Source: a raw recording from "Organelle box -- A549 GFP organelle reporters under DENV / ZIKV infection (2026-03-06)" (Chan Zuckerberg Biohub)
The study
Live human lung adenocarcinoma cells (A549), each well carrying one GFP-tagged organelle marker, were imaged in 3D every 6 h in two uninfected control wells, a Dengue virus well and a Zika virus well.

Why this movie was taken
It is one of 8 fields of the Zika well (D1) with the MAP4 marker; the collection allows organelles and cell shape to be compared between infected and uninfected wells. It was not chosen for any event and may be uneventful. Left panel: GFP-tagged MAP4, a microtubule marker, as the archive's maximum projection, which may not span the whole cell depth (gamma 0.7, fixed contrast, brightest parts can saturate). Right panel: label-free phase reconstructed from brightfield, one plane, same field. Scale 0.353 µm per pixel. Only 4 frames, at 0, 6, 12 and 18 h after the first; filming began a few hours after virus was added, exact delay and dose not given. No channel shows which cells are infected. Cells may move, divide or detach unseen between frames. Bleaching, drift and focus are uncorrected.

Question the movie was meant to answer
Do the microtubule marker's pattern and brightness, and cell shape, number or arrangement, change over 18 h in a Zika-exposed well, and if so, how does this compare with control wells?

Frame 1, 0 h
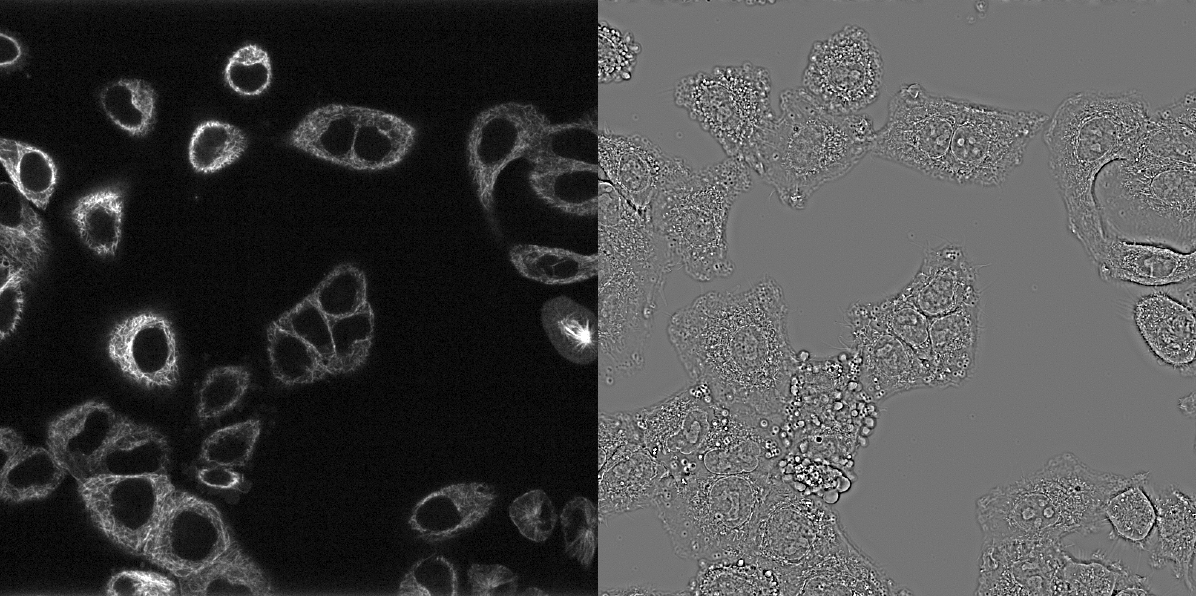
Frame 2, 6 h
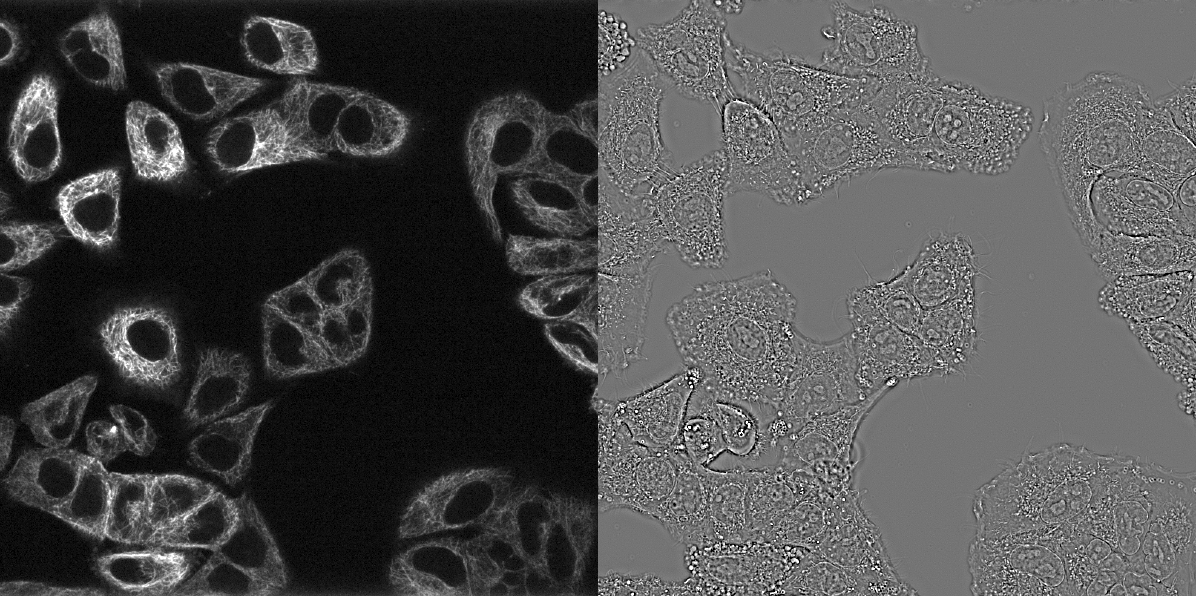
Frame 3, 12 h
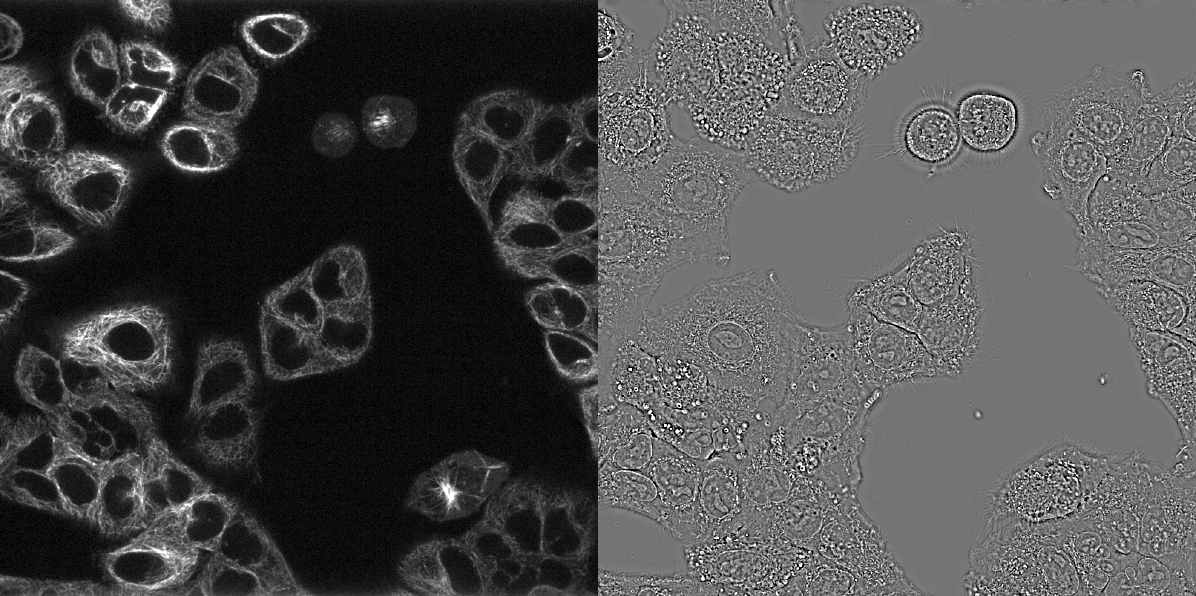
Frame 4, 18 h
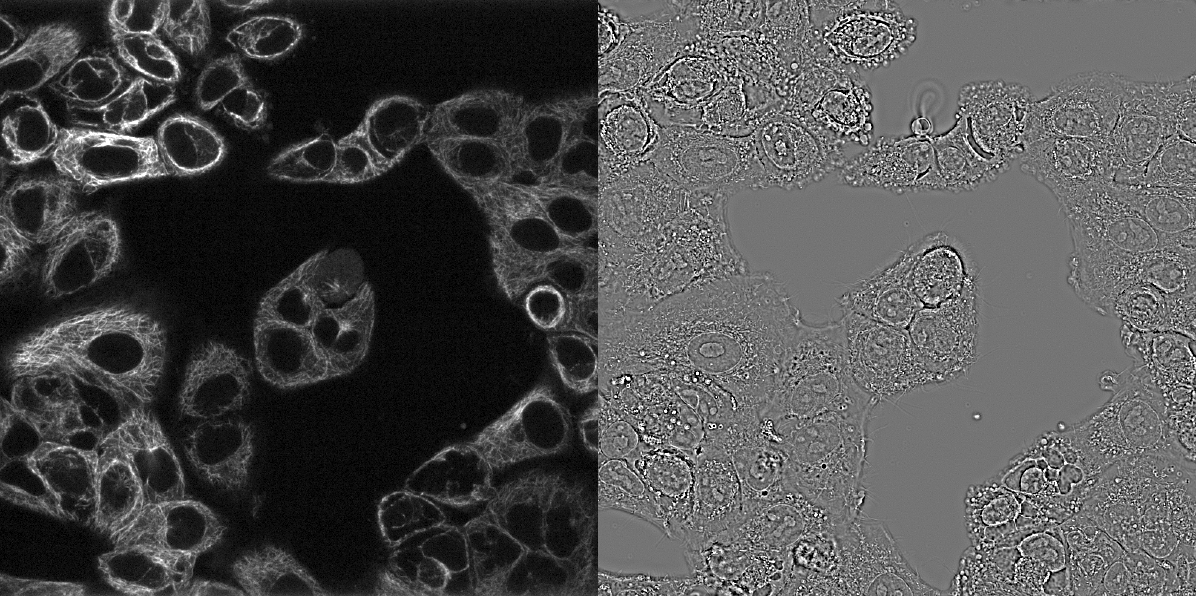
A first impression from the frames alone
A perinuclear MAP4 cage may be caught partly built at 12 h and closed at 18 h, with a neighbour in an intermediate state. Seen: at 12 h a cell here has a thick smooth MAP4 rim around one side of its nucleus, while the other side opens into a compartment still filled with mesh. At 18 h a cell in nearly the same place has a closed, even ring around the nucleus and a compartment beside it that holds only a few thin strands. The adjoining rectangular cell keeps an outer mesh and also has a bright rim tight around its nucleus. Established: microtubule and vimentin cages surround Zika replication membranes in A549 cells. Inference: if this is one cell, the cage closes from the nuclear side while its interior loses microtubules, so peripheral mesh and perinuclear rim can coexist before the mesh is lost. The notes describe the end state but not this order.

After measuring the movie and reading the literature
Microtubule ring around nucleus and side compartment
In one Zika-exposed field, what is probably one cell changes in six hours from a microtubule wall hugging its nucleus beside an ordinary mesh to one smooth ring around the nucleus and a nearly empty side compartment, an arrangement already described in infected cells, but whether this cell was infected is untested.

What is missing comes first. This cell has no viral label, no z-stack and no frames between 12 and 18 h, so infection, cage shape and order cannot be tested here. The automated count that could have linked rings to infection did not: 5 of 71 dark regions in Zika fields, 3 of 66 in uninfected ones (p=0.72). The detector finds the target but misses most rings visible by eye, so it is weak evidence either way.

Microtubules in flat A549 cells normally form a mesh around the nucleus, often denser on one side. Flaviviruses gather membranes into a compartment beside the nucleus, and microtubules come to enclose it. The first reader proposed that a cage is half built at 12 h and closed at 18 h.

The two images are real and different, in 1 of 1 presumed cell. At 12 h a bright MAP4 wall lies on both sides of the nucleus, with mesh to the right. At 18 h a cell about 3 µm away has one smooth ring around the nucleus and a side compartment together, with only a faint strand between them. The nucleus-side wall falls from 0.52 to 0.16, the outer arc rises from 0.32 to 0.55, and their ratio falls from 1.70 to 0.29. Compartment signal above the nuclear level drops roughly 60%; phase drift is near zero and saturation minor.

The proposed order does not follow. The nucleus was already walled at 12 h, and that wall largely disappears beside the compartment. The 12 h look is not specific: 3 of 5 hand-picked uninfected cells had a brighter nuclear wall than outer edge, 2 of 5 the reverse. The rectangular neighbour cannot be tied to any stage.

By eye, the end state was marked in 12 of 27 Zika tiles, 2 of 9 Dengue and 0 of 18 uninfected. Scoring was not fully blind, tiles are not independent, and there is one well per virus. Rim contrast did not separate conditions.

My best explanation is a Zika-type cage around nucleus and replication compartment, about 55%. The main rival is a taller, rounder cell whose side wall projects as a ring (30%). The projection could contribute to both the ring and the fading; a flat lamella outside the ring argues against rounding alone.

The geometry is published: in Zika-infected A549 a microtubule cage surrounds the asymmetric replication vesicles and the nucleus (PMC13288479); a viroplasm cage is known in SNB19 (PMC8699624). The only possible addition is a same-cell before-and-after view, which two frames cannot establish. The record reports none of it. Imaging every 10-15 min with z-stacks, then antigen staining, would settle it.

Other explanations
1. Cell rounding: the ring is the side wall of a taller cell, about 30%. For: sharp phase outline at 18 h; tight rims are common at 0 h in every well, uninfected included (0.24-0.44 of dark holes). Against: a flat lamella stays outside the ring; rounding alone does not obviously remove the mesh and nucleus-side wall. Needs the z-stack.
2. Different cells at 12 and 18 h, about 25% (overlaps with the others). For: 6 h gap, crowding. Against: ~3 µm shift, same gap, similar lamella.
3. The 12 h state is ordinary polarity, not a building stage, about 85% (a claim about 12 h only). Uninfected 0 h cells gave septum/outer 0.66-like contrast: 0.78/0.52, 0.26/0.11; two uninfected 6 h cells gave the reverse, 0.41/0.53 and 0.52/0.64, and one 0 h cell 0.30-far, septum 0.66, outer 0.45. Hand-picked cells, 5 in all, 3 of 5 with septum brighter.
4. Projection or height change, about 10-15%: the projection may not span the cell, so a height change could dim the mesh and wall. A field-wide focus loss is unlikely because neighbours keep sharp mesh.
5. Non-viral stress or dying cell, about 10%; not excluded.

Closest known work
Nearest: PMC13288479 (selected passages opened). Zika- and West Nile-infected A549; MT cage around asymmetric replication vesicles and nucleus; cages in ~80% of Zika-infected control-siRNA cells at 24 h. Same: cell line, virus, geometry. Differs: fixed immunofluorescence with viral antigen, tubulin not MAP4, no same-cell before/after in the passages read. Left as new: only a possible same-cell before/after.
- PMC8699624 (selected passages opened): Zika in SNB19; MT network rearranges to a cage round the viroplasm in 92% of wild-type cells with mature viroplasm; mature viroplasm in 23% of infected cells at 12 h, 79% at 24 h; live EB3 imaging of infected cells, with MTs growing from the centrosome and around the viroplasm. Differs: cell line; no cage-building sequence seen in passages read.
- PMC10766649 (selected passages opened): Zika tubulin cage depends on SUN2; fixed at 24 h.
- PMC10754076 (selected passages opened): live ER clustering into a perinuclear replication compartment, independent of microtubules.
- PMC12968617 (not opened; abstract): vimentin cage in Dengue/Zika.

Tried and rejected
- Rim/outside contrast around dark holes: no separation of conditions at 18 h (fraction >2.5: Zika 0.11, 0.00, 0.32; uninfected 0.05, 0.00; Dengue 0.03); it misses or splits many rings.
- Automated ring-plus-compartment detector: catches the target at 18 h and not its 12 h state, but 5/71 Zika vs 3/66 uninfected at 18 h, 5/71 vs 6/63 at 12 h, 2/62 vs 6/54 at 6 h. Too insensitive and non-specific to count as evidence for or against.
- GFP registration: shifts driven by changing cell footprints; raw phase used.
- Tracking back to 6 h and 0 h: candidates only, too loose for lineage.
- Rectangular neighbour as an intermediate: not linked to a later closed ring; rejected as evidence of order.

